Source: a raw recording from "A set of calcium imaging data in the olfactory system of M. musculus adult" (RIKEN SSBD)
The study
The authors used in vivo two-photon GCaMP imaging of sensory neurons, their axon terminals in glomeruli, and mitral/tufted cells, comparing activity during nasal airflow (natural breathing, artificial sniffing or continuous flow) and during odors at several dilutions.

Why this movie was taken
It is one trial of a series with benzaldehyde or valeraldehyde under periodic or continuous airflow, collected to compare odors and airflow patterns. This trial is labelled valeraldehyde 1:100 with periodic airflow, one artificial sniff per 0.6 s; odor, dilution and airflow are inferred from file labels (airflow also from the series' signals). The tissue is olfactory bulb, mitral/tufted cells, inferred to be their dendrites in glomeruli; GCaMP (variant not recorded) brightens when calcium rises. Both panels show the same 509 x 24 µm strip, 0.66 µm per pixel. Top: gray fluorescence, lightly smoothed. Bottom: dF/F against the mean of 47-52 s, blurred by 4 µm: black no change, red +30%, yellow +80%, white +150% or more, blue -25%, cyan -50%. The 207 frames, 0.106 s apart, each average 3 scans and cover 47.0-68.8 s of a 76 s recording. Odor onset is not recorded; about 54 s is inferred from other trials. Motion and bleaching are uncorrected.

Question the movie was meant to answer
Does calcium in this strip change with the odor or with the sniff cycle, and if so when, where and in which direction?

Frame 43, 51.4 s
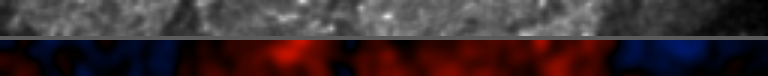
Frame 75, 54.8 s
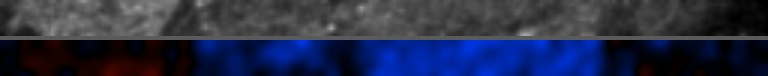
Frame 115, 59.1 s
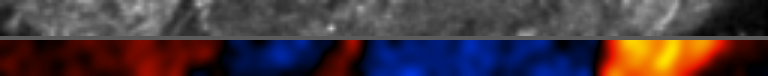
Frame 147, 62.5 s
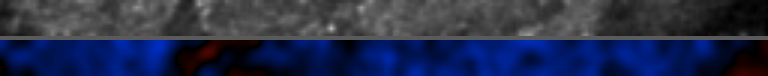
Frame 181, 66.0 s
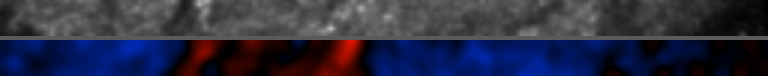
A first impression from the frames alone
The post-odor overshoot moves to different dendrites within the same territory. Before odor (51.4-54.4 s) the sniff peak in this core is strongest in a small seam-side patch with fine bright processes. After valeraldehyde (66.0-68.8 s) the raised calcium also covers, and by 68.8 s is strongest in, oblique streaks on the gap side, roughly 40-50 µm away, which were weak before. The overshoot is therefore not one gain change applied to a fixed pattern. Inference: it may recruit another subset of tufts (for example tufted versus mitral, or a second glomerulus grazed by the plane), or odor may leave local inhibition uneven across the territory. The familiar curled processes reappear in place, which argues against a large focus change.

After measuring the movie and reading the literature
After valeraldehyde, quiet dendrites join the airflow rhythm
In one small region of one mouse's olfactory bulb, some dendrites that barely followed the air pulses before a smell followed them strongly for about seven seconds after valeraldehyde ended, in both of the two trials examined, while neighbours 40-50 micrometres away changed much less; leftover odor has not been excluded as the cause.

Two limits come first. There is no blank trial or odor trace, so clean air after the odor is assumed, and everything rests on two valeraldehyde trials in one field.

The strip crosses several glomerulus-like territories that pulse with the artificial sniff. In one, between a dark gap and a seam, sniff-locked calcium was said to move to other dendrites after odor. In 2 of 2 valeraldehyde trials the pattern does change, but by addition. Gap-side amplitude rises 1.81- and 1.42-fold, seam-side 1.29- and 1.08-fold. A spot at the gap edge exceeds its largest pre-odor cycle in 10 of 10 post-odor cycles in each trial. Ten and nine of 15 gap tiles take part, against one and two in the pre-odor null. Pixels chosen in one trial rise 2.6- and 3.3-fold in the other. The seam side does not lose amplitude; the gap side leads only in dF/F.

Timing shifts too. The spot lags the curled process by 89/101 ms before odor, 201/188 ms during it and 10/12 ms after. Selection-free pixels advance less, by 50-60 ms. The change begins one or two sniffs after offset, near 61.5 s rather than 66 s, and lasts to the clip's end without clear growth or decay. Trial 63 starts with the pattern weak again.

Benzaldehyde speaks partly against a simple story. In 2 of 2 trials the gap-side gain is absent (0 of 15 tiles), but those maps also depart from a pure gain change, with the seam rim rising about 1.5-fold. The plane differs slightly, so odor specificity is unproven.

Could processing have made this? Averaging three scans, the light smoothing and the 47-52 s excerpt baseline cannot create a site-selective rise in raw amplitude that repeats at the same pixels, though they blur timing, and normalisation does exaggerate the gap side's lead. The movie is uncorrected, but shift is under 0.6 px and a gain, shift and defocus model explains only 3-4%. Without a z-stack axial motion is unlikely, not closed.

The cause is untested. Leftover odor is a serious rival: a similar preparation reads small post-odor transients that way (PMC6597857), and the spot also responds during odor. Against it, phase and map differ from those in odor and strongly responding neighbours are below baseline. Release from inhibition by depressed neighbours is my inference. Mitral, tufted or foreign-glomerulus identity cannot be told.

Sister-cell diversity is known (PMC6597857, PMC5890244). What remains new is the post-odor redistribution of the airflow rhythm within one territory; ten searches found no such report. The probable source paper, Iwata et al. 2017, could not be read, so its silence is not established.

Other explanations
Rivals 1, 2 and 5 are not exclusive of one another. 
1. Residual valeraldehyde driving a sensitive subset (0.3). For: PMC6597857 assigns small post-odor transients to incomplete clearance; the spot also responds at odor onset and stays raised during odor. Against: phase differs from that in odor (10 vs about 200 ms); change map barely related to the odor map (r 0.13-0.17); strongly responding neighbours are below baseline. Amplitude does not decay, slope per cycle 0.01 and -0.44; I withdraw my earlier statement that it grows. Not excluded: low concentration may act differently and receptors adapt. 
2. Second glomerulus or a juxtaglomerular process grazed by the plane (0.3; concerns whose dendrite it is). For: edge position, late odor phase, own onset response. Against: after odor its phase equals the core's within about 10 ms. Unresolvable in a 24 um strip. 
3. Axial drift or sniff-locked motion (0.07). Against: shift/defocus 3-4%, seam troughs unchanged, the spot returns to 0.93 of F0 at 61.3 s in Val62 before rising within sniffs, same in two trials. No z-stack, so not formally closed; dot centroids vary 0.2-1.5 px within sniffs, before and after alike. 
4. Fixed pattern with one gain, or display normalisation (0.03): rejected by raw amplitudes and the scale test. 
5. Sensory-axon rebound rather than bulbar circuit (0.25): not testable.

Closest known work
Nearest opened: PMC6597857 (passages). Same: mouse, artificial inhalation, two-photon GCaMP of M/T cells; sister tufted cells of one glomerulus differ in inhalation-linked timing (SD of onset about 45 ms). Differs: measured during odor; post-odor transients treated as residual odor; in the passages read, no before/after map of the clean-air pattern. Left as new: the within-territory change in amplitude and phase of the airflow rhythm after odor, lasting about 7 s. 
PMC5890244 (passages): sister M72 M/T cells diverge for most ligands; first sniff only; spikes, no post-odor period. 
PMC8059884 (passages): glutamate onto M/T tufts with facilitating, adapting and suppressive inhalation responses and some slow return after offset; no sub-glomerular redistribution in the passages read. 
PMC8275716 (opened, no matches for offset, rebound or post-odor). 
PMC4585128 (abstract only): habituation after 30 s odor through reduced peripheral input; wide-field, later odor responses fall. 
PMC3578271 (abstract only): juxtaglomerular cells coding offset; different cells.

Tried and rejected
Single gain factor on a fixed map (rejected). Drift, focus and saturation (unlikely). Odor map as predictor of the valeraldehyde change (r 0.13-0.17; for benzaldehyde 0.71-0.79, i.e. persisting suppression). Growth of the effect over 62-67 s: withdrawn. 'No redistribution after benzaldehyde': withdrawn; only the gap-over-seam form is absent. Redistribution elsewhere: not detected in centre or left territory, the latter insensitive. Dot-centroid motion: weak evidence. First registration script failed, replaced; the imposed-shift control in a check validates the shift/defocus regression, not the registration.

